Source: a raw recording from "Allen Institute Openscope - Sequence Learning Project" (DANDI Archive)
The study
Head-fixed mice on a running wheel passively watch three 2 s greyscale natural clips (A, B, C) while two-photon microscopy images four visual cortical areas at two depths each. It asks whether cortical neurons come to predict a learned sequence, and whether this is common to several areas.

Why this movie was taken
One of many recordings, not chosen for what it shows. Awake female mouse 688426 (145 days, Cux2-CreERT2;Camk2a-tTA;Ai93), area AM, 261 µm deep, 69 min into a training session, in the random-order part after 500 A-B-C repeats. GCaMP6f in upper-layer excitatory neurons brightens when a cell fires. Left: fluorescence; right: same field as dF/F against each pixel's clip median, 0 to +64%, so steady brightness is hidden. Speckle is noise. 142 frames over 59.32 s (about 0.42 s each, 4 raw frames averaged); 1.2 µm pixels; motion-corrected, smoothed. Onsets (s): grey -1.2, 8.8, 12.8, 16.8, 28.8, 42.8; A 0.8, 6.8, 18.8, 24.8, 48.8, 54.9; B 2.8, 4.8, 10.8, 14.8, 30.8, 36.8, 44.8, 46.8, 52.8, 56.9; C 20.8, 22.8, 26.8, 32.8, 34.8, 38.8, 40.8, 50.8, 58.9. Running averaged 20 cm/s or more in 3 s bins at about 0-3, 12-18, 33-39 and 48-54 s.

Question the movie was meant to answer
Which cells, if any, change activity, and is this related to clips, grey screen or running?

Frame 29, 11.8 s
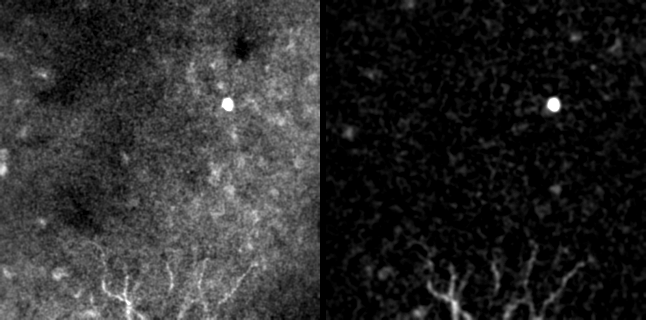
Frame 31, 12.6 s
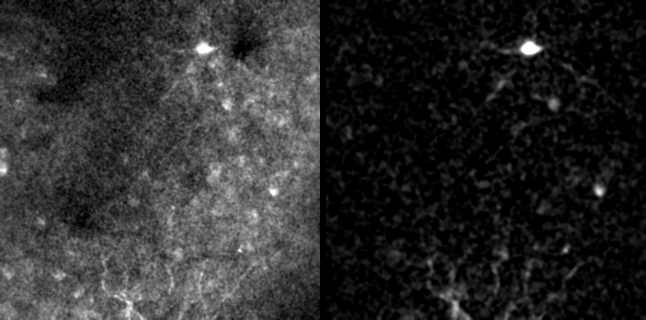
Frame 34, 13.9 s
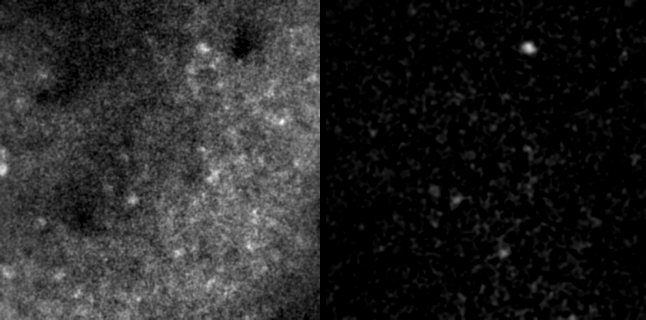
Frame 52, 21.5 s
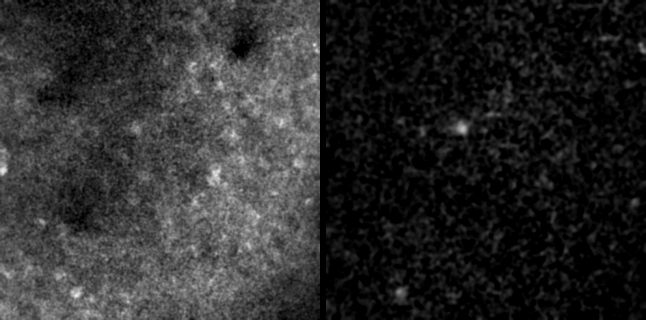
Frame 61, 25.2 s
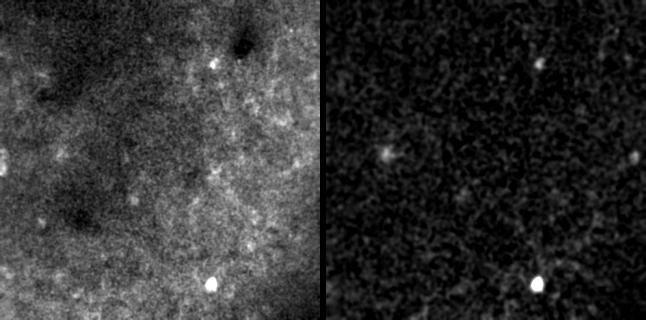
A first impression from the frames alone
One dendritic arbor fills with calcium as a whole four times, across B, C onset and grey, three of them within about 7 s. Seen: the same branch pattern lights at 11.8-13.0, 40.8-41.7, 43.3-43.8 and 47.5-48.0 s. Thin branches and trunks brighten in step, about as strongly as many active somata; no other neuron here shows its arbor so completely. After about 28 s of silence, three events come within about 7 s. Known: back-propagating bursts or dendritic spikes can fill whole arbors. Inference: this is an episodic bursting mode that no single stimulus or running state requires. The left and right branch groups leave the field separately, so these could instead be two neurons bursting in lockstep, which would be more unusual.

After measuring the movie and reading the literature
Off-screen neuron's branches light up together
Branches of what is probably one nerve cell lying just outside the picture lit up together four clear times in a minute, as expected when a cell fires a burst of impulses, and branches around cell bodies that are in view do much the same in other recordings.

What cannot be tested comes first. No soma is visible for these branches, and no z-stack, paired plane, full session or unaveraged frames were available. That they belong to one neuron, and that spikes fill them, is inference.

What is seen is clear. At the lower edge a set of fine dendrites, invisible at rest, lights in four of four claimed events (frames 29-32, 98-100, 104-105, 114). Peaks are 4.9 to 7.2 times the largest signal from 140 displaced copies of the mask, and background and registration are nearly unchanged. The branches also appear in the plain fluorescence panel, so dF/F processing did not make them. Left and right groups rise in the same frame every time; with the mask drawn from the first event, they correlate at 0.87 on the rest. A shared gain explains 97.5% of variance, with a small misfit. Frames are 0.42 s, so faster order is hidden.

Three of the first reader's details fail. A weak candidate event at 28.6 s interrupts the silence. The branches are dimmer than most active somata. Three events within 6.4 s is unremarkable (P=0.11 to 0.24), and a 59 s excerpt can create such grouping. An episodic bursting mode is not shown. Events fell in B, C, grey and B, too few to test tuning.

The likeliest account, about 78%, is one upper-layer neuron firing bursts that back-propagate. In six in-view cells from four of five other movies (three mice), 17 of 20 dendritic events accompanied a somatic rise, and 17 of 21 somatic rises had a dendritic event. Held-out arbor sectors of the cells with repeated events correlate at 0.46-0.89. Dendrites faded faster than the soma in four of five cells, not in the fifth.

Several results do not help this reading. Only two of five branch lines point to a shared spot beyond the edge; three miss by 29-49 px. Two cells with a single event gave held-out correlations near zero, which tests nothing. Three dendritic events had no detected somatic rise. One of three arbor-cell pairs in another movie correlated at 0.70, so lockstep neurons remain possible, about 12%, although only 1 of 2,397 bright-spot pairs here exceeds 0.8.

No source paper was found. Nearest is Kerlin et al., which showed that most dendritic transients in L2/3 cells with this indicator are global; Francioni et al. found sibling-branch correlations of 0.92 in L5 tufts. Nothing substantive is left as new. The practical value is a caution that such branches could be segmented as several cells (inference).

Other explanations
(1) Two or more neurons in lockstep, about 12%. For: branches leave the field separately, 3 of 5 lines miss the common point; one of three pairs of arbor-bearing cells in other5 correlates at 0.70. Against: 4 of 4 events shared at zero lag; only 1 of 2,397 bright-spot pairs here exceeds 0.8. Test needed: tracing; cannot be run.
(2) Dendritic spikes without somatic firing, about 6%. For: no soma seen; 3 of 20 dendritic events elsewhere lacked a detected somatic rise. Against: both sides take part 4 of 4 times; 17 of 20 elsewhere do accompany the soma; Kerlin et al.. Test needed: soma recording; cannot be run.
(3) Crosstalk from the paired plane, about 3%: still a neuron, but not at this depth. Test needed: the paired plane; cannot be run.
(4) Axial movement or epileptiform population event, together about 1%: background stable; 1-5 somata active in event frames, mean 2.3 overall.
A separate question, episodic bursting: neither shown nor excluded, P=0.11-0.24.

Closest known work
Nearest: PMC6821494 (Kerlin et al. 2019, eLife; opened passages). L2/3 basal and apical dendrites with Ai93 GCaMP6f in behaving mice; most dendritic transients coincide with global events. Same: whole-arbor events in L2/3 cells with this indicator. Differs: motor cortex, task, soma imaged. Left as new: only the area (AM) and passive clips, which is not a new finding.
PMC6974354 (Francioni et al. 2019, eLife; opened passages): V1 L5 apical tufts, sibling-branch r=0.92, about 3% branch-specific transients, coupling unaffected by visual stimulation or running. Differs in cell type and compartment.
PMC5604087 (Steinmetz et al. 2017, eNeuro; opened passages): epileptiform events in 1 of 7 Cux2;Camk2a-tTA;Ai93 mice; population-wide, unlike this.
PMC6879601 (L2/3 V1 dendrite ablation): abstract opening only; different question.

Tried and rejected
In-field soma following the arbor: best r 0.34 of 70 bright spots, none. Motion, focus, global brightness: no change large enough. Clustering: not significant. First regression masks in other movies kept pixels near the soma or mixed two cells (left-right 0.43 in other5) and were dropped. Sector correlations of 0.61-0.93 in a check were measured on the events that drew the masks; the held-out values in a check are lower and replace them. Common-point geometry: bootstrapped, 2 of 5 lines only. L_trunk at 117-118 and R_trunk/R_outer at 61 rose alone; overlapping somata are a possible cause, and these could instead be small branch-specific events. 'No other neuron shows its arbor so completely' holds by eye; two in-field somata show partial dendrites, 56 and 76 px.
Processing: 4-frame averaging merges anything faster than 0.42 s, so 'in step' means within a frame, and could hide an order or two close events. Smoothing and dF/F cannot create the branches, which are also present in the left, non-dF/F panel. Cropping removed only 10 raw px, so it does not explain the missing soma. The 59 s excerpt can create apparent grouping.

